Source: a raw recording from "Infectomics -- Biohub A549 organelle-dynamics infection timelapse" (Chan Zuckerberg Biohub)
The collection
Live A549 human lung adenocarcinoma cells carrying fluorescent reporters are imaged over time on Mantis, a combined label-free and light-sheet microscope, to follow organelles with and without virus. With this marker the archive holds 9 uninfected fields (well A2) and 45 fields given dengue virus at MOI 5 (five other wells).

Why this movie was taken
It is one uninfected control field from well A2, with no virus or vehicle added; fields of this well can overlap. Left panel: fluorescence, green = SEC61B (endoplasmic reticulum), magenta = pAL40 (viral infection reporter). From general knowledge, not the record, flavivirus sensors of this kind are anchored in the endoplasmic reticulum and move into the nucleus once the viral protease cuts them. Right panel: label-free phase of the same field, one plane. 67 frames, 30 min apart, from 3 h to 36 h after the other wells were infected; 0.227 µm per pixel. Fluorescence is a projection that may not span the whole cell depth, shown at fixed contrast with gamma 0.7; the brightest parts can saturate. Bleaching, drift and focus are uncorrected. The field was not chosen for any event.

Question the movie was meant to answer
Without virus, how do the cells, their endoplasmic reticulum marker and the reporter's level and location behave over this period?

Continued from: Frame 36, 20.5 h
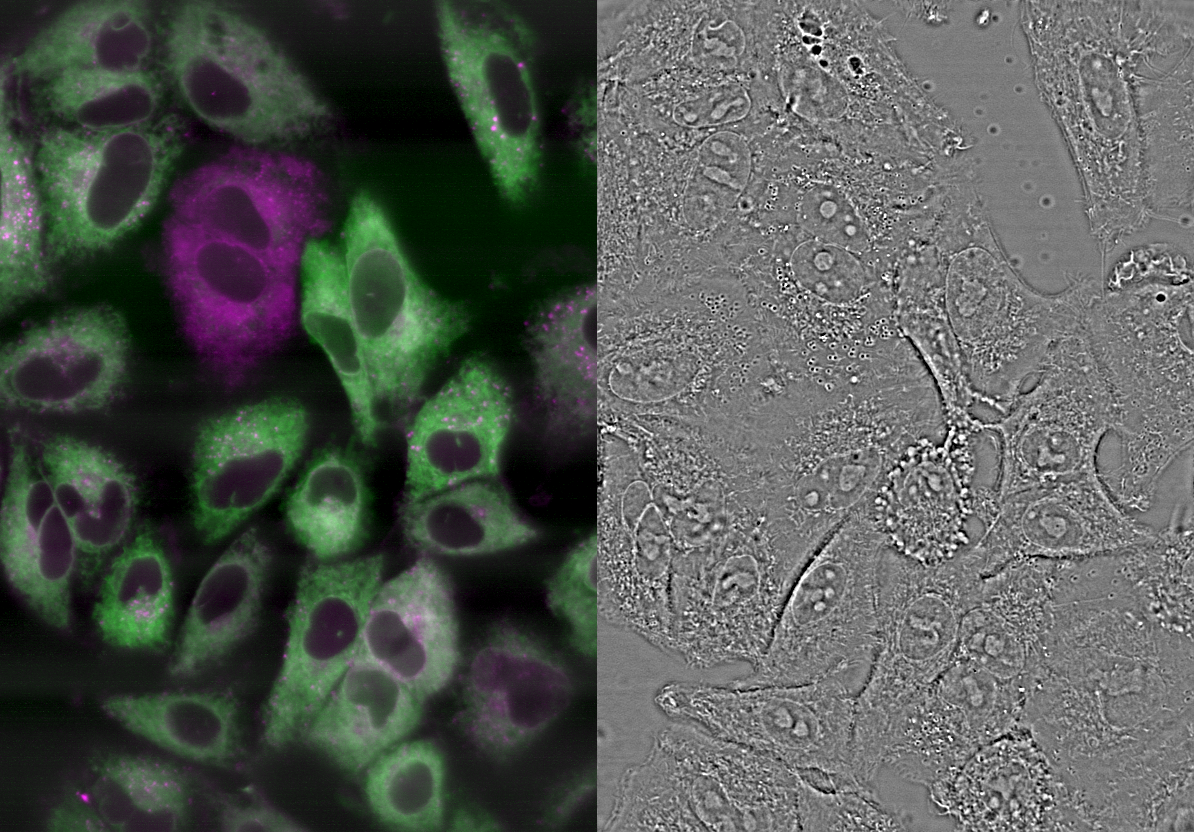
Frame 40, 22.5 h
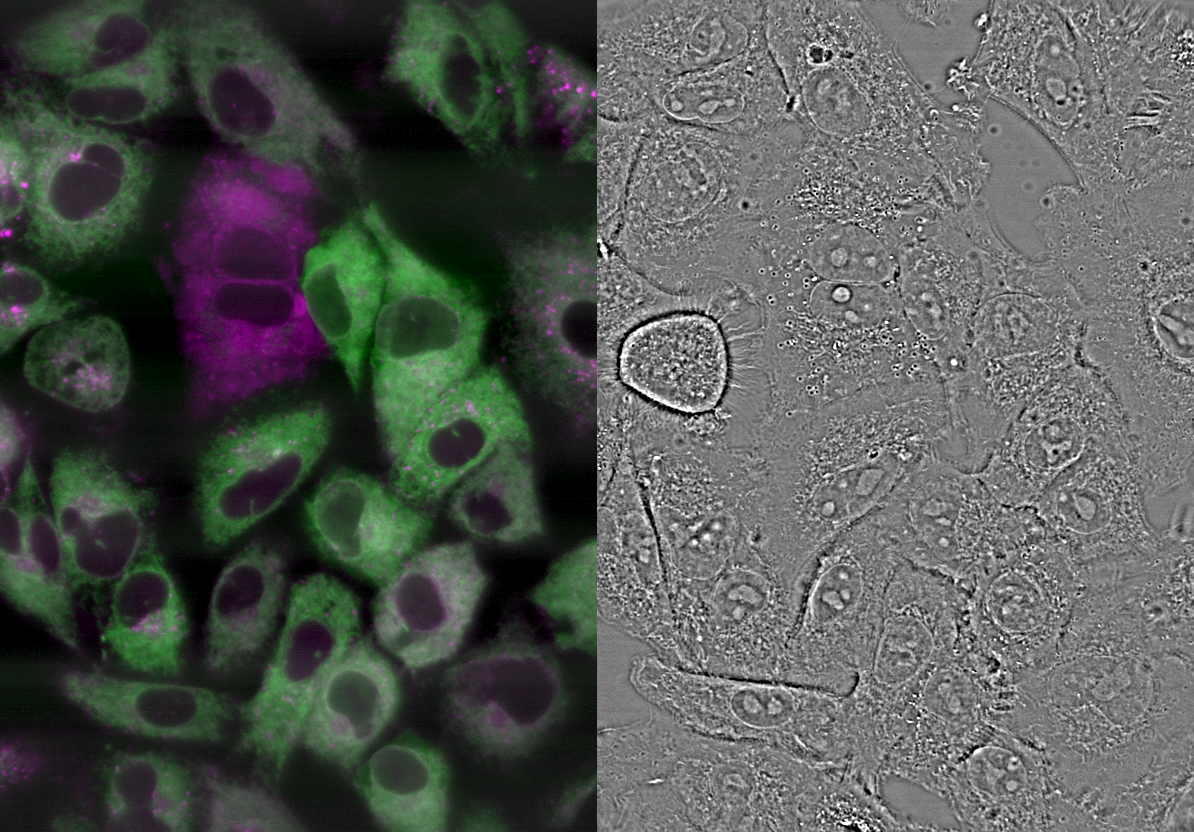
The new SEC61B-bright daughters complete their early G1 recovery. Their nuclei become deeply lobed at 21.0 h, then smooth and enlarge, probably as envelope and chromatin expand. The lower daughter loses its blebs and spreads into the lower-right island. A thin thread between them persists until 22.0 h and is no longer evident at 22.5 h, compatible with late abscission or retraction-fibre release. The undivided sister also extends down to that island, and the open substrate above narrows.

A cell beside the left edge rounds between 22.0 and 22.5 h, leaving retraction fibres. Its clear nuclear void disappears while reporter puncta lie centrally, probably reflecting mitotic envelope breakdown. In infected fields this could mimic nuclear reporter entry. Another left-edge cell has probably divided.

The strong-reporter nuclei still exclude reporter but now abut along a flat face. A thin label-free line between them runs slightly past both nuclei, as expected for the border of two closely apposed cells.

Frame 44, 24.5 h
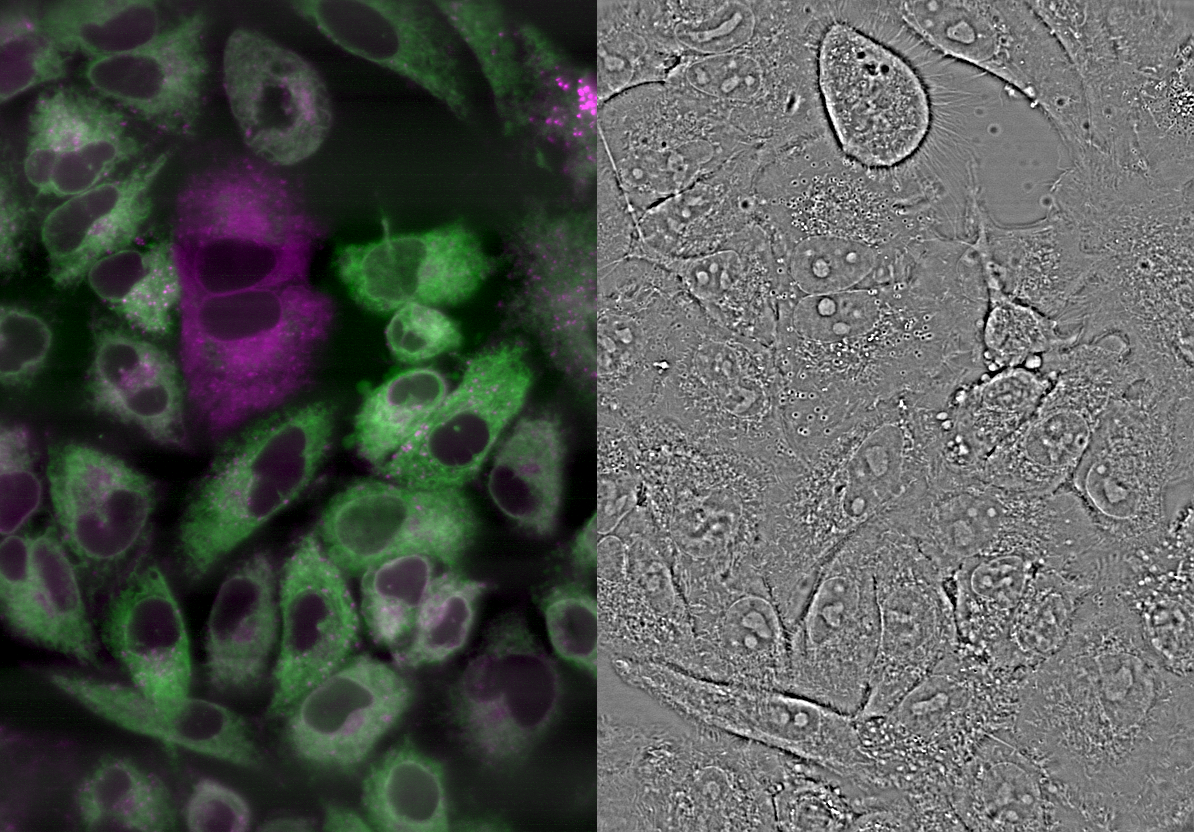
The uninfected culture enters a burst of mitosis: four cells complete division, and others at the right and lower edges probably do too. The rounded left-edge cell is two blebbing daughters by 23.0 h, and both have dark, lobed nuclei by 23.5 h. Its central reporter puncta were therefore a mitotic state, not lasting nuclear entry. An upper-left cell divides by 23.5 h, as does one in the lower-right island after its nucleus gives way to irregular voids at 23.0 h.

The SEC61B-bright cell that is probably the undivided sister rounds by 24.0 h. Folded ER surrounds its dark central zone, as expected when membranes are kept off chromosomes and spindle (in other human cells ER is packed outside a membrane-free spindle zone [PMC9066052]), and it is two cells by 24.5 h. If the lineage is right, its cycle lasted about 20 h, against 16 h for its sister, so sisters drift out of synchrony.

The vacuolated upper cell has just rounded on retraction fibres. The strong-reporter nuclei remain dark, 13.5 h after division.

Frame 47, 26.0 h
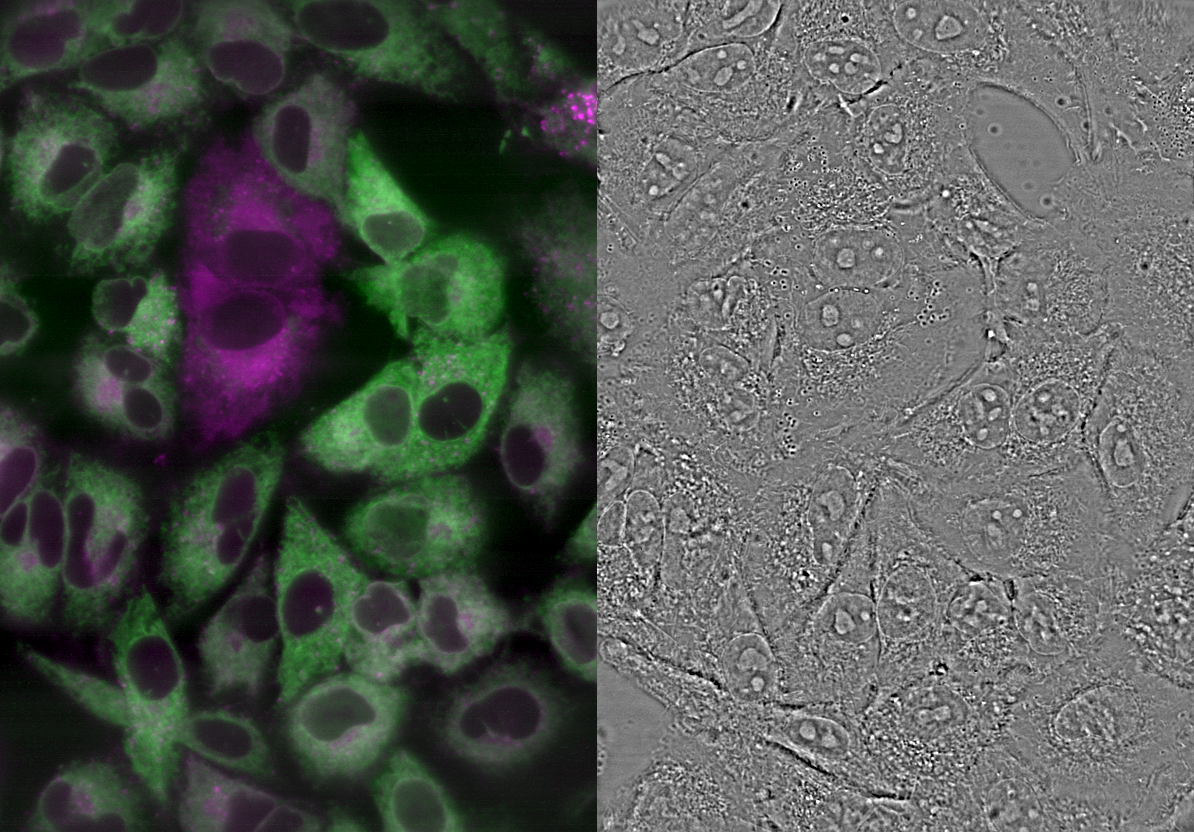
The culture moves from division into G1 respreading, with one more mitosis. The vacuolated upper cell, rounded at 24.5 h, is two daughters by 25.0 h, and by 25.5 h both are flat with reporter-dark nuclei. Its vacuoles therefore did not prevent division.

The new SEC61B-bright daughters diverge. The lower loses its blebs, its nucleus smooths and enlarges, and it settles against its neighbour. The upper fills a long process across the adjacent spread cell at 25.0 h; by 25.5 h its nucleus has shifted about 20 µm, to the far side. A thin strand already lay along that path at 24.5 h, so a retained adhesion probably guided rapid, contractile translocation, as in the 20.0 h division.

Elsewhere, an elongated cell's nucleus pinches into two lobes with SEC61B at the fold, probably envelope infolding without division.

The strong-reporter nuclei still exclude reporter 15 h after division. The upper looks hazier at 26.0 h, possibly from overlying cytoplasm.

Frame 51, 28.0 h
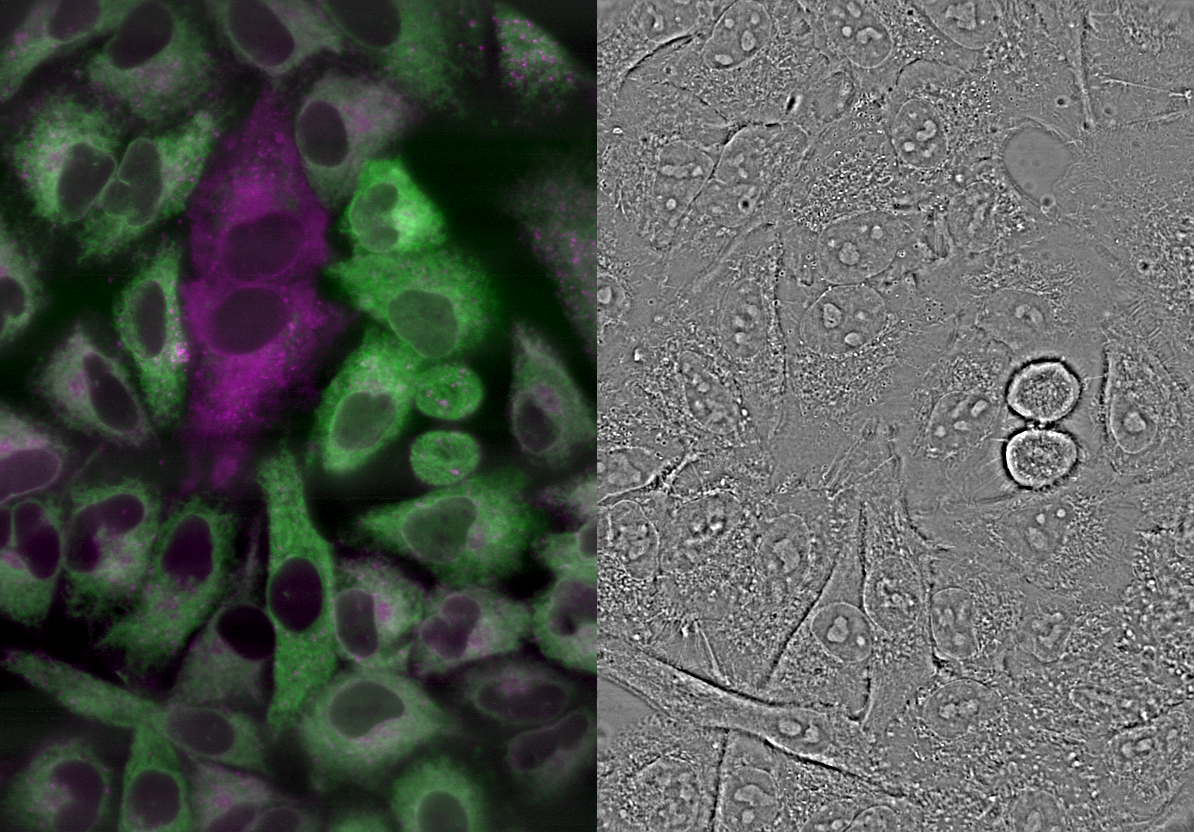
Two more uninfected cells divide, showing how fast these cells pass from flat interphase to paired daughters. The large, dim-SEC61B cell in the lower-right island is flat at 26.5 h, a sphere with a central bar (probably metaphase chromosomes) at 27.0 h, and two blebbing daughters at 27.5 h. By 28.0 h these have flattened, with dark nuclei. A SEC61B-bright cell follows. Its ER-lined nuclear notch, carried for many hours, identifies it as the upper of the two compact cells that were tethered at the start. By 27.5 h it has rounded and its ER encloses an irregular chromosome zone; at 28.0 h it is two compact spheres, both with inherited reporter puncta. It divides about 24 h after the tether parted, so its early compact shape did not mean it had left the cell cycle.

The elongated cell's pinched nucleus is one nearly smooth oval again by 27.0 h, which supports reversible infolding rather than division.

Neighbours spread into the bare upper gap, which shrinks to less than half its area.

The strong-reporter nuclei remain darker than their cytoplasm and rimmed by reporter 17 h after division.

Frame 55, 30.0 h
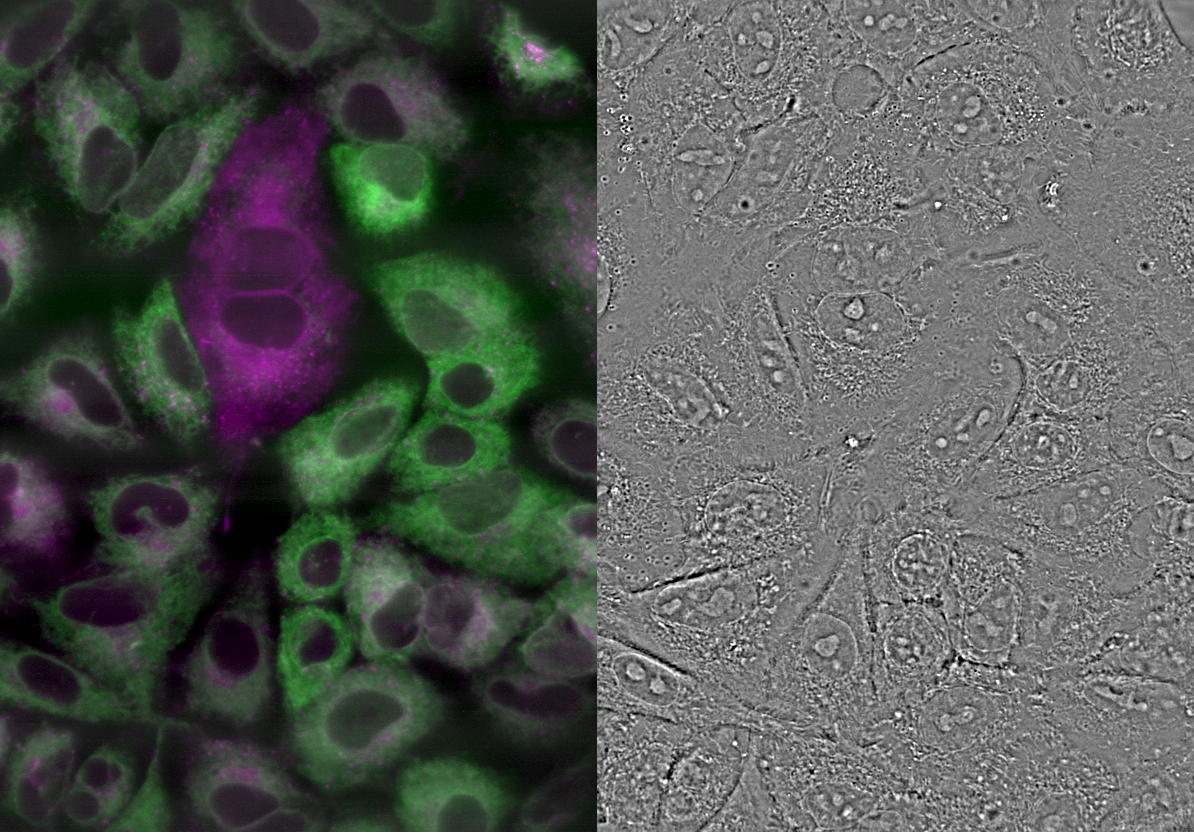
The culture keeps dividing, and the long, narrow SEC61B-bright cell shows that spindle shape does not prevent mitosis. Still stretched with a round, dark nucleus at 28.5 h, it is a short capsule by 29.0 h, probably near anaphase, and two daughters by 29.5 h. By 30.0 h both have dark nuclei and are respreading. It can be followed back to the lower of the two cells tethered at the start, so that pair divides within about 1.5 h of each other after some 25 h. Sister cells often have similar cycle lengths [PMC7018508], so this supports the view that the tether was a cytokinetic bridge.

The two spheres seen at 28.0 h rebuild reporter-dark nuclei by 28.5 h, which then round out as the cells flatten. A lower-left cell also rounds by 29.0 h and divides by 29.5 h. At the upper-right edge, a puncta-rich cell probably divides: it rounds on retraction fibres, and its reporter then sits in one tight cluster. The bare upper gap closes, probably through neighbours spreading.

About 19 h after division, the lower strong-reporter nucleus is still clearly dark, but the upper one is hazy, only slightly dimmer than its cytoplasm. Overlying ER or focus could do this, and one frame cannot exclude some entry. The lower cell's tail retracts to a thin, bulb-tipped strand.

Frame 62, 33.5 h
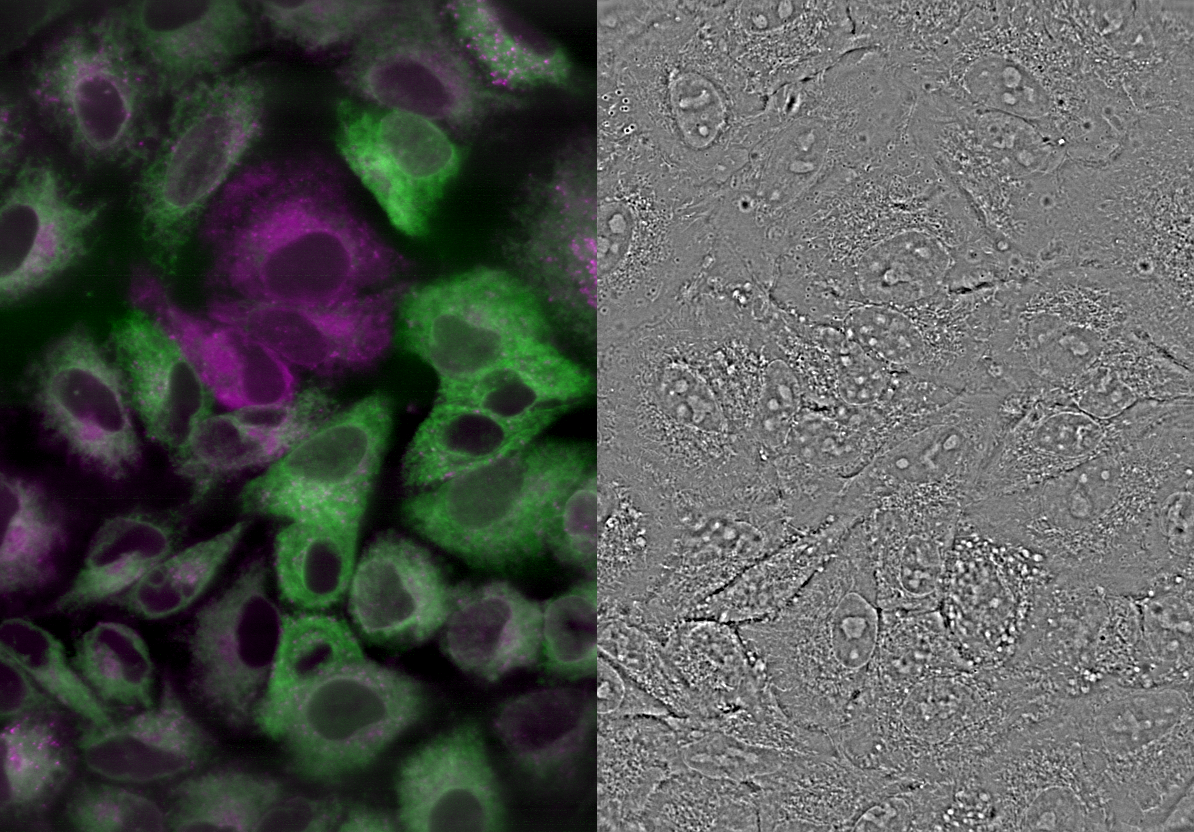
The lower strong-reporter cell enters mitosis while its sister stays in interphase. It absorbs its tail by 31.0 h, and by 32.0 h it is rounded, with reporter excluded from an irregular chromosome zone, while its sister stays flat with an intact nucleus. By 32.5 h it is two daughters, about 21 h after its own birth. Their lobed nuclei are dark at once, smooth by 33.0 h and still exclude reporter, so exclusion survives a second mitosis at high expression; one daughter wedges beside its SEC61B-bright neighbour. The sister's nucleus, hazy at 30.0 h, is clearly darker than its cytoplasm again by 33.0 h without dividing, which makes overlying ER or focus the likelier cause of that haze than released reporter.

The cell with the C-shaped nucleus rounds by 31.0 h and is two by 32.0 h, so a deeply folded nucleus does not block division. One daughter then moves roughly 20 µm to lie beneath the new strong-reporter daughters. Its large-nucleus neighbour below shows a probable metaphase bar at 33.0 h and is two cells by 33.5 h, one of them already drawn out into a spindle. Proliferation thus continues despite crowding.

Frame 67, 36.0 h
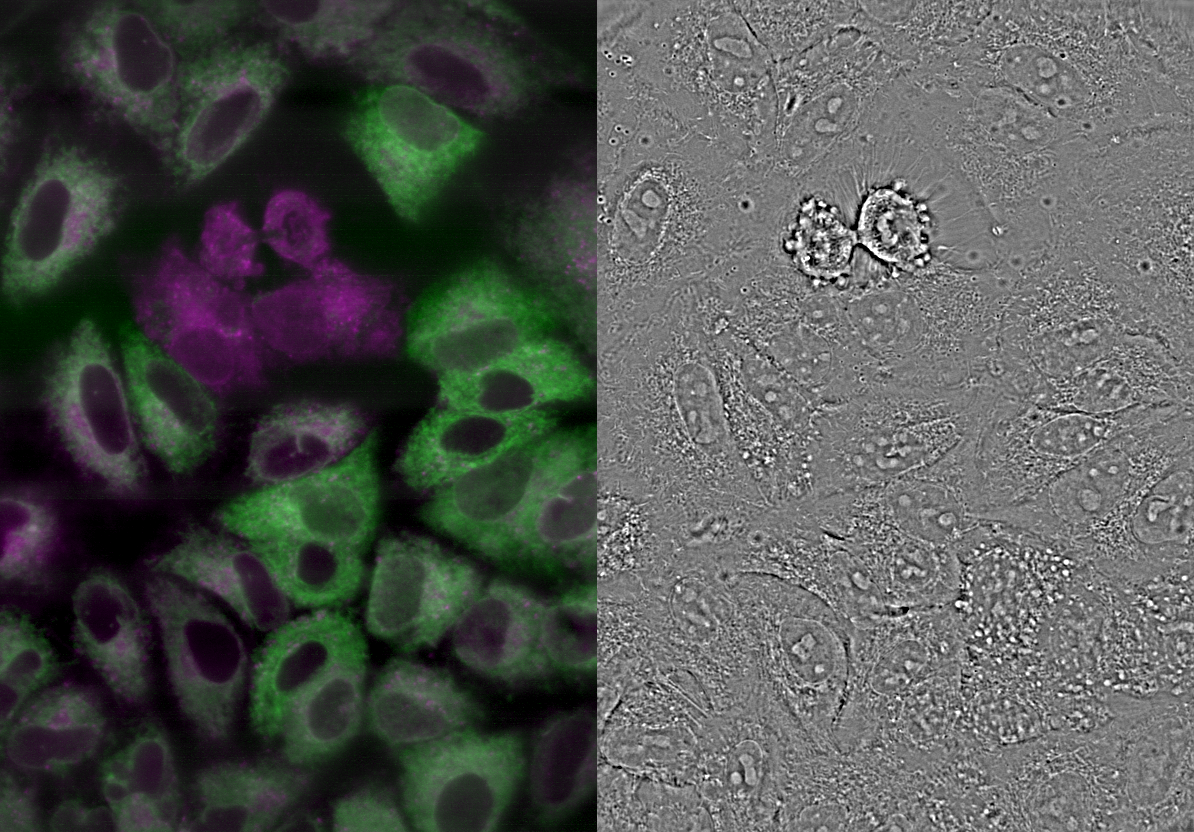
The strong-reporter family enters another mitosis. The upper sister stays flat with a clearly dark nucleus until 35.0 h, rounds by 35.5 h with reporter around an irregular chromosome zone, and at 36.0 h is two blebbing daughters on retraction fibres, joined by a narrow neck. Born together at 11.0 h, the sisters divided about 21 and 25 h later. The lower sister's daughters now spread and dim, and their nuclei are only about a fifth dimmer than the cytoplasm. Their aunt's nucleus, equally hazy at 30.0 h, became dark again without dividing, so overlying ER or focus is the likelier explanation, but exclusion is less certain there.

A large lower cell is round by 34.5 h, its ER enclosing an elongated zone in which the chromosomes probably already lie as two separating masses, and has divided by 35.0 h. One daughter presses against or overlaps a SEC61B-bright neighbour, whose nucleus shows as a crescent at 35.0 h and is nearly oval by 36.0 h; overlap could hide part of it. The spindle-shaped daughter born by 33.5 h moves away from the cell beside it and wedges into the bright cluster, its lobed nucleus smoothing.

Across this control, cells proliferate and retain ER signal, without clear, lasting nuclear reporter accumulation.

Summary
These uninfected A549 cells form a proliferating, motile epithelial culture that turns scattered islands, with nearly half the substrate bare at 3.0 h, into a nearly continuous layer by 36.0 h. Divisions recur from 3.5 h and cluster around 22.5–24.5 h; from 13.5 to 19.0 h migration dominates, and initially compact cells spread and bridge islands. At mitosis cells round up on retraction fibres, and SEC61B-marked ER surrounds the chromosome zone. After division the daughters often bleb, rebuild dark, frequently lobed nuclei and respread, usually within about an hour.

Three pairs can be followed to their next division. The strong-reporter cell divides at 11.0 h; its daughters stay side by side and divide at 32.5 h and 36.0 h. SEC61B-bright sisters born by 4.0 h divide at 20.0 h and 24.5 h. The two compact cells tethered at 3.0 h, probably sisters, divide at 28.0 h and 29.5 h. Each lineage broadly keeps its expression level, while brightness falls as cells spread. Growth and spreading together close the bare gaps, and division continues despite crowding.

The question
Without virus, SEC61B keeps marking cytoplasmic ER and nuclear rims, and reporter stays mainly outside interphase nuclei, even through two mitoses at high expression (3.0, 15.5, 20.5 and 33.0 h). Reporter level differs greatly between cells. The strong family dims more than twofold, but its spread area roughly doubles and its summed signal ends within about a fifth of its start, so spreading and sharing between daughters explain most of the dimming. Bleaching, new synthesis and incomplete depth still prevent a true measure of abundance.

Two cautions apply. Central puncta in a mitotic cell at 22.5 h resolved into dark nuclei by 23.5 h. Strong-reporter nuclei are sometimes hazy, the upper sister's at 30.0 h and the lower daughters' at 36.0 h; the first cleared without division, which favours overlying ER or focus. Two other control fields of this well also keep dark nuclei, although they may overlap this one. In one infected field at the same contrast, nuclei are dark at 3.0 h but reporter fills most of them by 12.5 h, far beyond any haze here. A published ER-anchored dengue reporter likewise enters nuclei from about 8 h [PMC9640912]. A false-positive rate still needs more control cells.

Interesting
1. Nuclear outlines are unstable in interphase, but not every lobe is a shape change. Nuclei looked lobed, pinched or crescent-shaped and recovered within hours, and a cell with a C-shaped nucleus still divided. In one case (16.5–19.0 h) ER crossing a cleft made and unmade two lobes while the label-free outline stayed single, and overlap may shape the crescent at 35.0 h. Cytoskeletal load or crowding could drive the real cases. Three-dimensional lamin imaging with actomyosin inhibition would test it.

2. Mitotic cells may keep a migration track. Near 20.0 h and 25.0 h, a daughter moved along a process or strand that existed before or during division, about 20 µm in half an hour in the second case. In other cells, daughters respread along retraction fibres into the mother's footprint [PMC7614879]. Two cases make this suggestive only. Imaging integrin and actin, and laser-cutting the process before division, would test it.

3. Reporter and SEC61B levels are uncoupled and heritable. The strong-reporter family stays SEC61B-poor for 33 h, perhaps through transgene copy number, integration site or silencing. I am confident of the persistence within one family, not the mechanism. Sorting clones and measuring transgene copies and transcripts would test it, and would show whether expression affects sensor performance.

